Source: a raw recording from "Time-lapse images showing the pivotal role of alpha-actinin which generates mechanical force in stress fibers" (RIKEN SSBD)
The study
The authors use mouse C2C12 myoblasts expressing either an shRNA against all four isoforms of the actin crosslinker alpha-actinin (a knockdown, not a knockout) or a non-targeting shRNA. The collection holds confocal time-lapse of stress fibers, FRAP of GFP-actin, and 4-hour migration movies on fibronectin-coated glass or soft gel.

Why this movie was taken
It is one of several control recordings in a single-cell migration assay, collected for comparison with knockdown cells and between substrates. Live cells expressing the non-targeting shRNA were seeded sparsely on a 2.3 kPa fibronectin-coated polyacrylamide gel and grown overnight. Grey is phase contrast (37 C, 5% CO2); there is no fluorescence. Single panel, 0.441 µm per pixel, field 353 x 265 µm; 25 frames, 10 min apart, 0 to 240 min. No stimulus or drug is recorded. Of 7 focal planes 2 µm apart, one is shown throughout. Contrast is fixed, so bright halos can clip; drift and background are uncorrected. Whole-field brightness changes and stationary blurred rings or shading are probably instrumental or optical (inferred).

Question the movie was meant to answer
How do control myoblasts on a soft substrate behave over 4 hours, in shape, protrusions and position, if they change at all?

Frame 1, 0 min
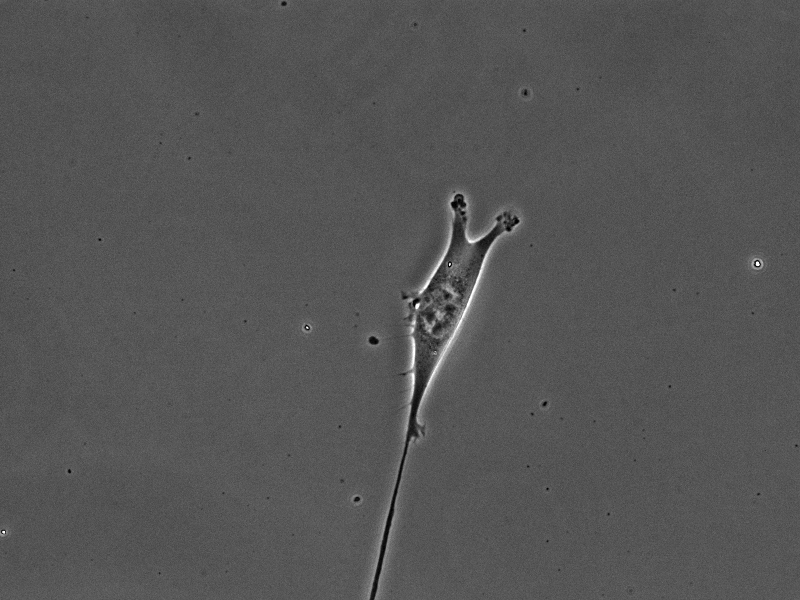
A single C2C12 myoblast, a muscle precursor, is gripping a soft fibronectin-coated gel and is already strongly polarised. In such cells, integrins link fibronectin to actin, actin polymerisation pushes protrusions outward, and myosin II pulls on actin bundles that alpha-actinin crosslinks. Migration needs these balanced: the front must adhere and the rear must let go. This control cell should keep its alpha-actinin, so the recording gives the baseline for how it protrudes, pulls and moves on a compliant substrate; neither the actin nor the adhesions are labelled.

The cell is stretched between opposing attachments. Two short arms fork from one end and finish in dark, knobbly tips, probably small ruffling or blebbing protrusions, while the other end narrows into a thin process at least 70 µm long that leaves the field, so its anchorage is unseen. The smooth, inward-curving edges between these sites suggest a cortex under tension. Fine threads along one flank are probably retraction fibres left where the edge withdrew, although filopodia would look similar, and a small spiky protrusion sits where the body meets the process. The forked end is probably the front and the process a tail that has not released, but one frame cannot show direction.

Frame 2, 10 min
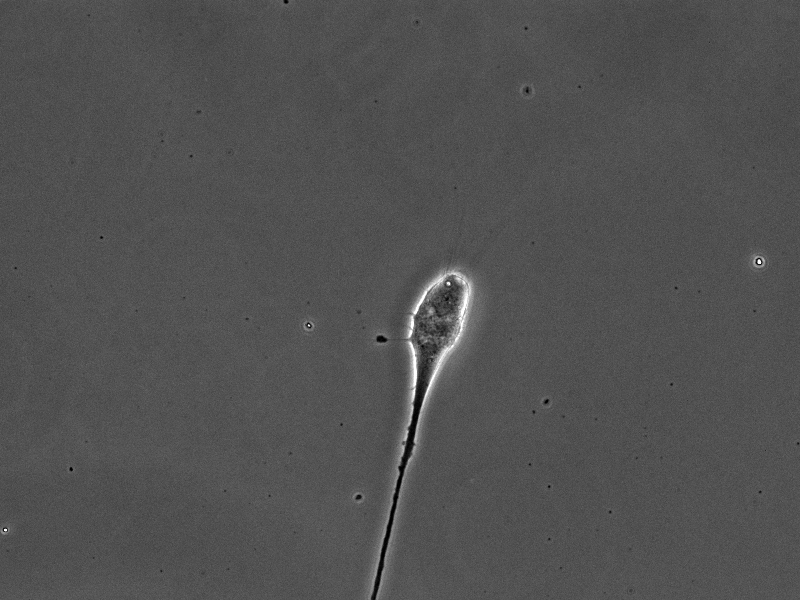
The myoblast has lost its hold at the forked end and recoiled toward the long process. Both arms have collapsed into one blunt, rounded end about 35 µm back from their former tips, at least 3 µm/min on average. Myosin II tension may have outpulled the adhesions there, or adhesion disassembly may have come first; ten-minute sampling cannot separate a snap from a steady retraction. Most adherent cells also reduce adhesion and then round as they enter mitosis (PMC10104879), and this retracting, thickening cell could be starting that. Faint threads running from the blunt end toward the lost tips are probably retraction fibres, still stuck to the fibronectin.

The body has shortened, and its stronger halo suggests it is thicker. The process remains straight, so it probably still holds beyond the field, and its base is now thicker and knobbly, perhaps from cytoplasm or slack membrane entering it. The spiky protrusion there is gone. A flank thread has drawn a dark particle about 3 µm closer, showing that it transmits force.

My earlier front-and-tail assignment is now doubtful: the forked end may have been a rear releasing, a front that failed, or simply the first attachment to go.

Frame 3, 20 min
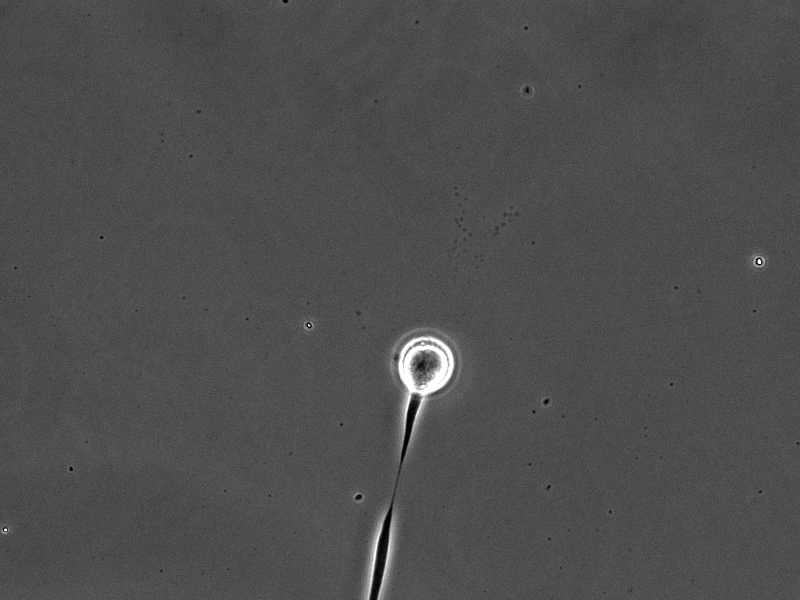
The myoblast has let go of nearly everything except the long process and has rounded up, probably to enter mitosis. Its body is now a compact sphere about 25 µm across with a strong halo, meaning it is much thicker, and its centre has moved roughly 20 µm toward the process. In mitosis, adherent cells lower their grip and RhoA stiffens the actomyosin cortex into a sphere (PMC10104879, PMC3763371). Losing adhesion alone can drive a similar rounding in interphase cells (PMC10165398), and the halo hides the chromosomes, so this is not settled; nothing indicates death. Either way, cortical tension would round the body while the remaining tether probably pulled it along. This is recoil more than crawling.

The threads at the former forked end have given way to two rows of small dots, probably beaded membrane remnants of retraction fibres, which supports that reading. The flank particle now appears to lie beside the sphere, probably reeled in by its thread.

The process has smoothed and thinned to roughly 1 µm midway, yet has widened beyond that point. Cytoplasm was probably redistributed to both sides, perhaps toward an anchored portion outside the field; a neighbouring cell there cannot be excluded.

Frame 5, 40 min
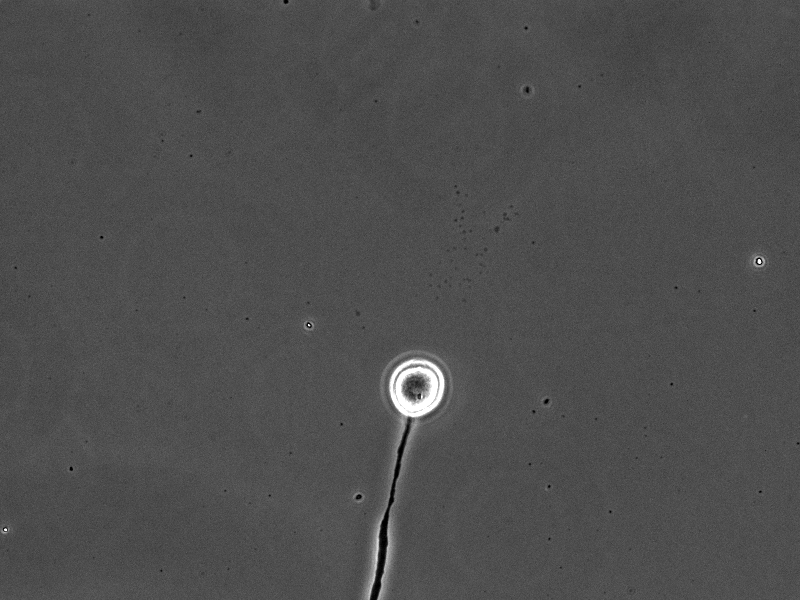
The rounded myoblast is now being drawn slowly along its remaining process. Its body moved about 11 µm in 20 minutes at a fairly even 0.5 µm/min, against roughly 20 µm in the preceding 10 minutes, so the fast recoil has given way to slow shortening or reeling in of the tether. The sphere has kept its size and halo, and no new protrusion grips the gel, so this is still not crawling.

The process has evened out: its wide base thinned as the body became rounder, while the narrow middle segment first shortened and then filled in. Cytoplasm probably flowed along it, which favours one continuous cell, though a touching neighbour remains possible. Its slightly bumpy, kinked outline may mean lower tension.

More dots have appeared nearer the cell, so retraction fibres are probably still breaking into membrane beads. A refractile granule on the body could be a vesicle or the reeled-in particle. A steady sphere held for at least 20 minutes fits mitosis, but no division is visible yet.

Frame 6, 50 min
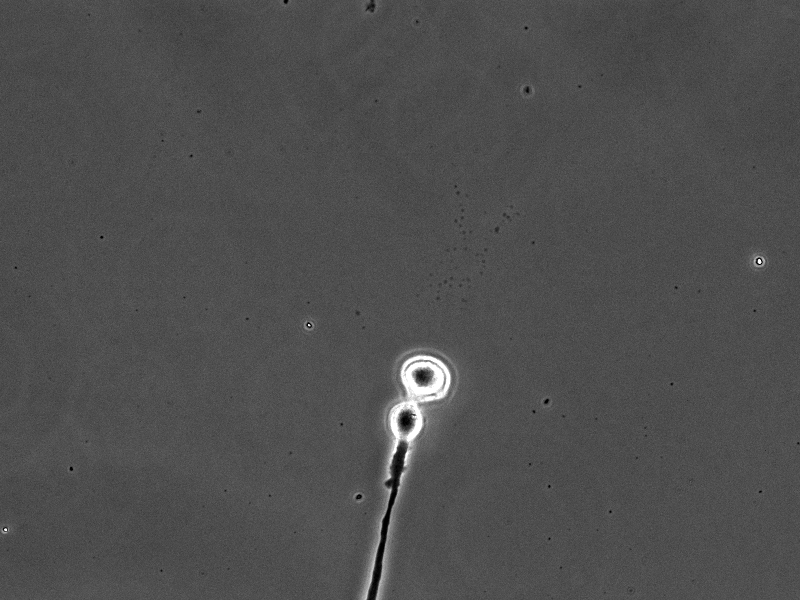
The myoblast is probably dividing: within ten minutes its sphere has pinched into two rounded bodies, centres about 21 µm apart, joined at a narrow waist. An actomyosin ring probably drove this between separating chromosome sets, though neither is labelled; whether the cytoplasm is still connected cannot be seen. Some 30 minutes of rounding before the split fits mitosis and makes mitotic rounding the likely cause of the earlier collapse. Squeezing of one cell into two lobes remains less likely.

The bodies lie within about 10 degrees of the process, as expected if the old adhesions and retraction fibres oriented the spindle, which happens in other adherent cells (PMC7614879), although the mother's elongated shape had the same axis. Their inheritance looks unequal. The process-side body is narrower but continuous with the tether, which has thickened to roughly 5 µm near it and grown a small side bump, probably cytoplasm entering as respreading begins. The other body is larger, with no visible attachment of its own to the gel.

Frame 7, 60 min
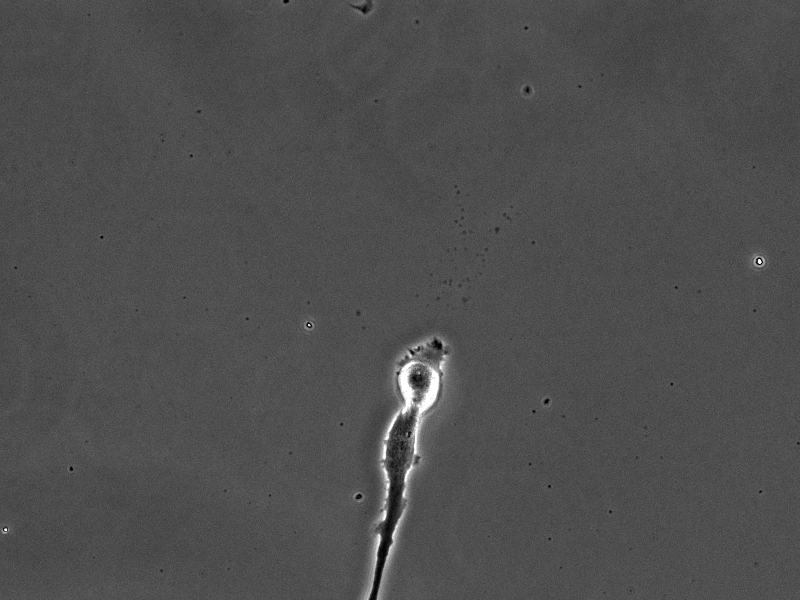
The two probable daughters are now respreading on the gel, each in its own way, which strengthens division over one cell squeezed into two lobes, although no nuclei are resolved. Leaving mitosis normally relaxes cortical tension and lets integrin adhesions and Rac/Arp2/3-driven actin protrusion return.

The process-side daughter has gone furthest: it has lost its halo and flattened into a spindle about 14 µm wide that merges with the process, with small spurs along both flanks. Inheriting that attachment probably gave it a ready-made track.

The other daughter is still thick and rounded, but has pushed a thin, ruffled fan about 11 µm out from its far side, away from its sister and toward the old retraction-fibre dots. Residual fibres or fibronectin contacts there may guide it, though polar protrusion is also typical after cytokinesis. The fan is the first clear protrusion of its own. A neck still joins the pair; whether it is an open bridge, a midbody or just contact cannot be seen.

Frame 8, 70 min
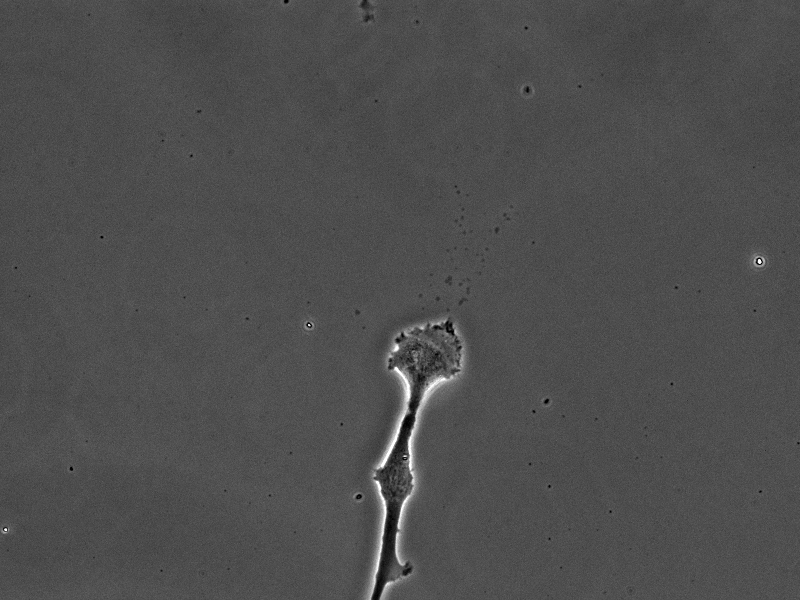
The probable daughters are now crawling apart, which makes division more convincing. Their main bodies went from roughly 30 to 55 µm apart, each moving about 11 to 13 µm away from the other.

The far daughter has lost its halo and flattened into a fan about 33 µm wide with a ruffled rim. Its front advanced about 8 µm, probably on Arp2/3-driven actin gripping the gel through new integrin adhesions. Its sides curve inward to a stalk, so the fan is probably pulling on the link to its sister.

The process-side daughter's widest part moved toward the process, carrying a refractile granule about 10 µm the same way, so its contents moved too. Most of its flank spurs are gone, while a knobbly side protrusion has formed farther along the process.

The pair still meet at a small notch that has hardly shifted while both bodies left it. It probably marks the old cleavage site. What their pull does to the bridge is open: traction is thought to thin and break it in fibroblasts, whereas in HeLa cells high bridge tension delays abscission (PMC9730121). No break is visible.

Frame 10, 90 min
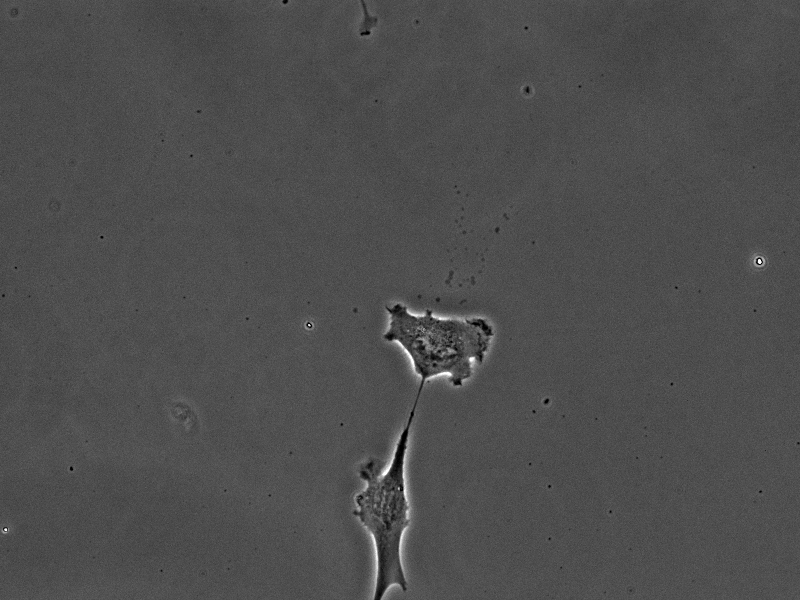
The probable daughters are pulling their link down to a thread, which strengthens the division reading. Their bodies went from about 55 to 73 µm apart, and on the far daughter's side the stalk, some 4 µm wide, became a strand near 1 µm thick, mostly in the last ten minutes. A small dark knot sits where the notch was, a likely midbody, though debris or a membrane bead would look similar. The thread is unbroken, so abscission cannot be claimed.

The far daughter has drawn its tail in and spread sideways to about 47 µm. Its front has stalled short of the fibre dots and now curves inward between corner protrusions, suggesting contraction between adhesions. Ruffling persists mainly on one flank, so it is probably repolarising, which weakens my idea of guidance by old fibres.

The process-side daughter has advanced about 11 µm along the process while flattening, and that track has widened. It also ruffles on one flank, so adhesion is probably no longer confined to the process.

A tip at the field edge is probably extending from another cell.

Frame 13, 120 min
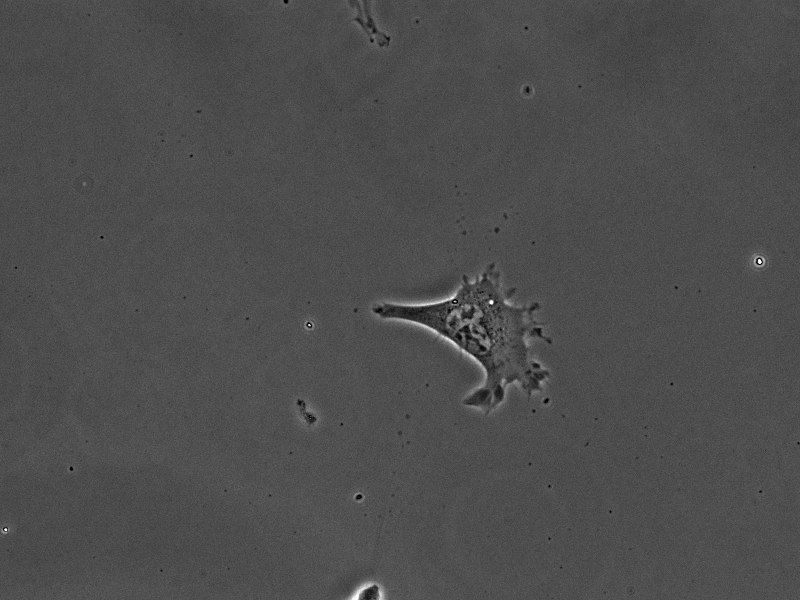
The probable daughters have separated, and each now behaves as an independent migrating cell. By 100 min the connecting strand had given way: the process-side daughter's tapering tail had collapsed into a blunt rear bearing retraction fibres, with at most faint threads between the pair. These gave way to a few dots. The suspected midbody cannot be followed, so true abscission and tearing look alike. Parting within about 50 minutes of the split is quick beside the 2 to 3 hours reported for adherent human fibroblasts (PMC5823655), where traction can also rupture a bridge, so tearing is plausible.

That daughter then slid along its track at about 2 µm/min, narrowing with a stronger halo, and has almost left the field. Such speed suggests that a released, contracting rear adds to any crawling.

The far daughter has repolarised across the old axis. Its spiky front advanced about 24 µm in 30 minutes, probably by actin assembly, while the opposite corner stayed put and was drawn into a tail, so that adhesion is probably holding. A single nucleus with dark, probable nucleoli now shows, as expected after mitosis. Its edge also reached the nearest fibre dots, so the earlier stall was temporary, but its main direction does not follow them.

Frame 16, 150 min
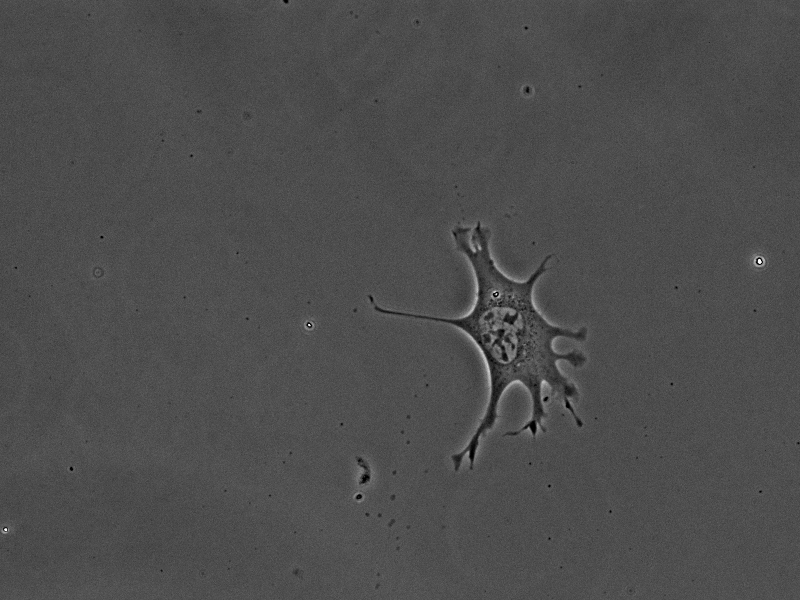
The remaining daughter is still spreading and moving away from its tail, but its single broad front has split into about seven arms. Its two side arms lengthened in opposite directions, widening the cell from roughly 64 to 109 µm, while the forward arms gained about 16 µm and the bays between them only about 9 µm. Actin assembly and adhesion are therefore probably concentrated at the arm tips, several of them fanned, with actomyosin tension curving the edges between them. I overstated its repolarisation: it is now closer to multipolar.

The nucleus moved about 15 µm forward, near 0.5 µm/min, while the tail tip held and the tail thinned from about 6 to 2 µm. Its contents probably drained into the body. By 150 min the tip is hooked, perhaps starting to slip. The nucleus has become a smoother, larger oval, consistent with post-mitotic growth plus flattening.

The sister left the field by 130 min, and the neighbour's tip withdrew after 140 min.

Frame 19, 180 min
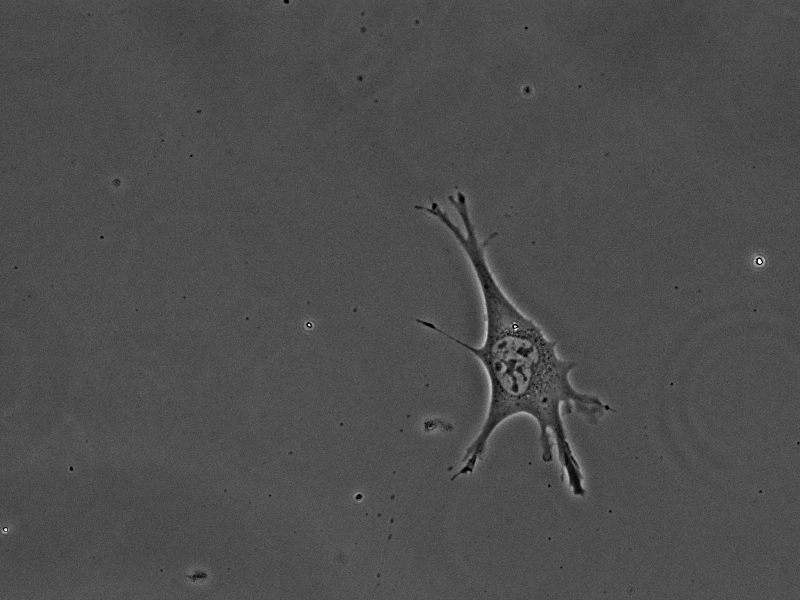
The remaining daughter is shifting from a multipolar shape toward an elongated one and turning along its new long axis. Most forward arms between its two ends have withdrawn or merged into a smoother edge, while the ends have spread from about 108 to 143 µm apart. Actin assembly and adhesion are therefore probably concentrating at fewer sites, with actomyosin tension straightening or curving the edges between.

One end is forked and gained most of its reach by 160 min. By 180 min one prong ends within about 2 µm of a tip of the mother's lost fork, where fibre remnants had lain. Daughters elsewhere respread along retraction fibres into the mother's footprint (PMC7614879), but the mother's second arm site stays empty, so chance is possible. At the other end, several arms compete: a fan widened and then shrank as a neighbouring arm extended about 18 µm between 170 and 180 min. The nucleus moved about 14 µm toward this end, still near 0.5 µm/min, and a refractile granule followed, so the cell body is translocating.

The suspected tail slip is now clear: the tip was drawn in about 23 µm at a fairly even pace, leaving a thin thread with a swollen end. Steady sliding suggests adhesions repeatedly yielding and re-forming, rather than one abrupt release, although ten-minute sampling could hide small snaps.

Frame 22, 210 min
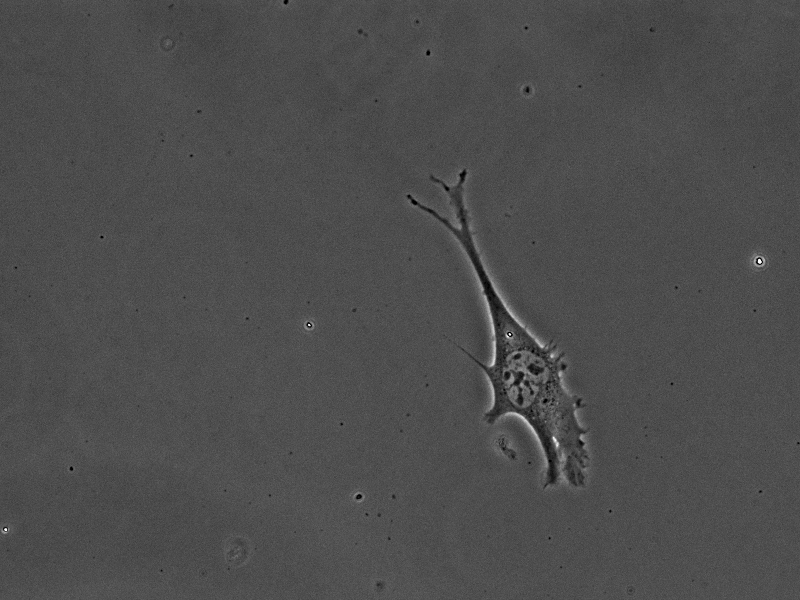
The remaining daughter is consolidating into a bipolar cell, supporting the elongation seen earlier. It has given up its side attachments. The arm between tail and broad end first lost its fanned tip and thinned, then withdrew about 20 µm after 200 min, suggesting weakening adhesions that finally yielded to actomyosin tension. The old tail's swelling merged into the body by 200 min, leaving a short spike and a faint thread, probably a retraction fibre.

At the broad end, the leading arm changed. The long arm retracted by about 11 µm and spread into a sheet by 190 min, which had split into several shorter arms by 200 min, while the short arm beside it grew about 16 µm and took over as the farthest point. By 210 min the shorter arms had merged again into a ruffled sheet, separated from its neighbour by a narrow slit. Actin protrusion there is probably being tested and rebuilt repeatedly. The side fan has shrunk to short spikes.

The cell is not simply heading that way: the forked end also extended, by about 6 to 10 µm, while its shaft narrowed. The nucleus moved only about 6 µm toward the broad end, stalling after 200 min, so opposing traction may now be nearly balanced.

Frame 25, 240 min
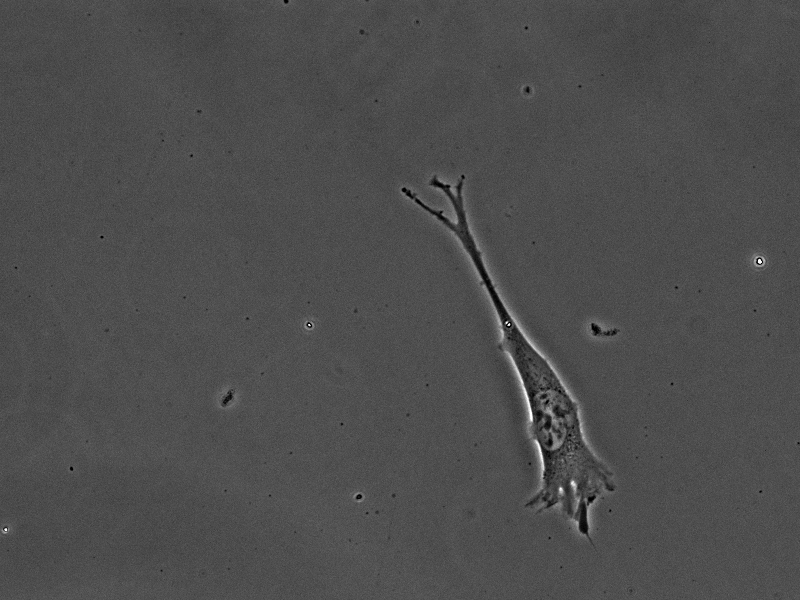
The remaining daughter has broken the stalemate: its broad end is now the clear front and the forked end an anchored rear. By 220 min its last side foot and old tail spike had withdrawn. Spiky arms along the opposite flank came and went by 240 min, so protrusion became confined to the front, probably as adhesions survived only there.

The front advanced modestly as a ruffled sheet, then sent out a narrow arm of about 14 µm after 230 min. The nucleus followed, moving about 21 µm, mostly after 220 min, and became narrower, probably squeezed as the cell body slimmed. The fork tips barely shifted, so the cell lengthened to roughly 170 µm and its shaft thinned, much as it was stretched at the start. The refractile granule stayed behind in the shaft, so contents no longer move together.

Over four hours this control lineage rounded, probably divided, respread and repolarised repeatedly; whether the rear now releases is not recorded.

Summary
A myoblast moves by pairing actin-driven protrusion and integrin adhesion at some edges with actomyosin contraction and release at others. This control cell began stretched between a forked end and a long process (0 min). It lost the forked end by 10 min, became a sphere by 20 min and was drawn slowly along the process until 40 min. The sphere split at 50 min, so the collapse was probably mitotic rounding, and old adhesions or the mother's shape may have oriented the division. The two probable daughters respread from 60 min, crawled apart and thinned their bridge to a thread by 90 min, then separated by 100 min. One slid along the inherited process and left the field by 130 min. The other spread into about seven arms by 150 min, then withdrew most of them. It became bipolar by 210 min and, by 240 min, had a ruffled front and a thin, anchored forked rear, about 170 µm long overall. Its nucleus moved about 42 µm between 150 and 240 min, near 0.5 µm/min.

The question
This movie answers it partly. The lineage changed strongly: stretched (0 min), round (20–40 min), fan-shaped (70 min), multipolar (150 min) and bipolar (240 min). Protrusions were repeatedly formed, tested and withdrawn, and the remaining daughter travelled by nuclear translocation with tail slip (150–180 min) and renewed front advance (220–240 min). Position is harder to interpret: early displacement was rounding and tethered pulling rather than crawling, one daughter left, and "the cell" changes identity at 50 min. The frames from about 120 min are the best guide to ordinary migration, though still soon after division. In three other control recordings most cells stayed spread, elongated or multi-armed, so the rounding here probably reflects division rather than soft-gel migration. One lineage cannot define typical control behaviour, and no knockdown or glass comparison is shown here.

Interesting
1. The mother kept a long process while round, and one daughter inherited it (20–60 min). The daughters then moved differently: one slid at about 2 µm/min, the other fanned out and changed direction. Inherited adhesions may set early migration mode. The unequal inheritance is fairly sure; its effect is a guess. Test: label chromosomes, membrane and paxillin across many divisions, and cut the process by laser.

2. The remaining daughter's forked rear formed over part of the mother's lost fork: one prong ended within about 2 µm of an old tip at 180 min and had grown some 8 µm past it by 240 min. The other old tip was not reoccupied. Residual fibronectin contacts or fibre remnants could favour adhesion, as when daughters elsewhere respread along retraction fibres (PMC7614879), but coincidence is possible; confidence is low. Test: compare landing sites with randomised tracks, and image labelled remnants and fibronectin.

3. The nucleus kept moving toward the eventual front while the forked rear held, then narrowed, and a granule lagged in the shaft (180–240 min). Front-directed pulling or rear contraction may drive it. The movement is clear, the force is not. Test: traction imaging with nuclear and myosin II reporters, plus local myosin inhibition.

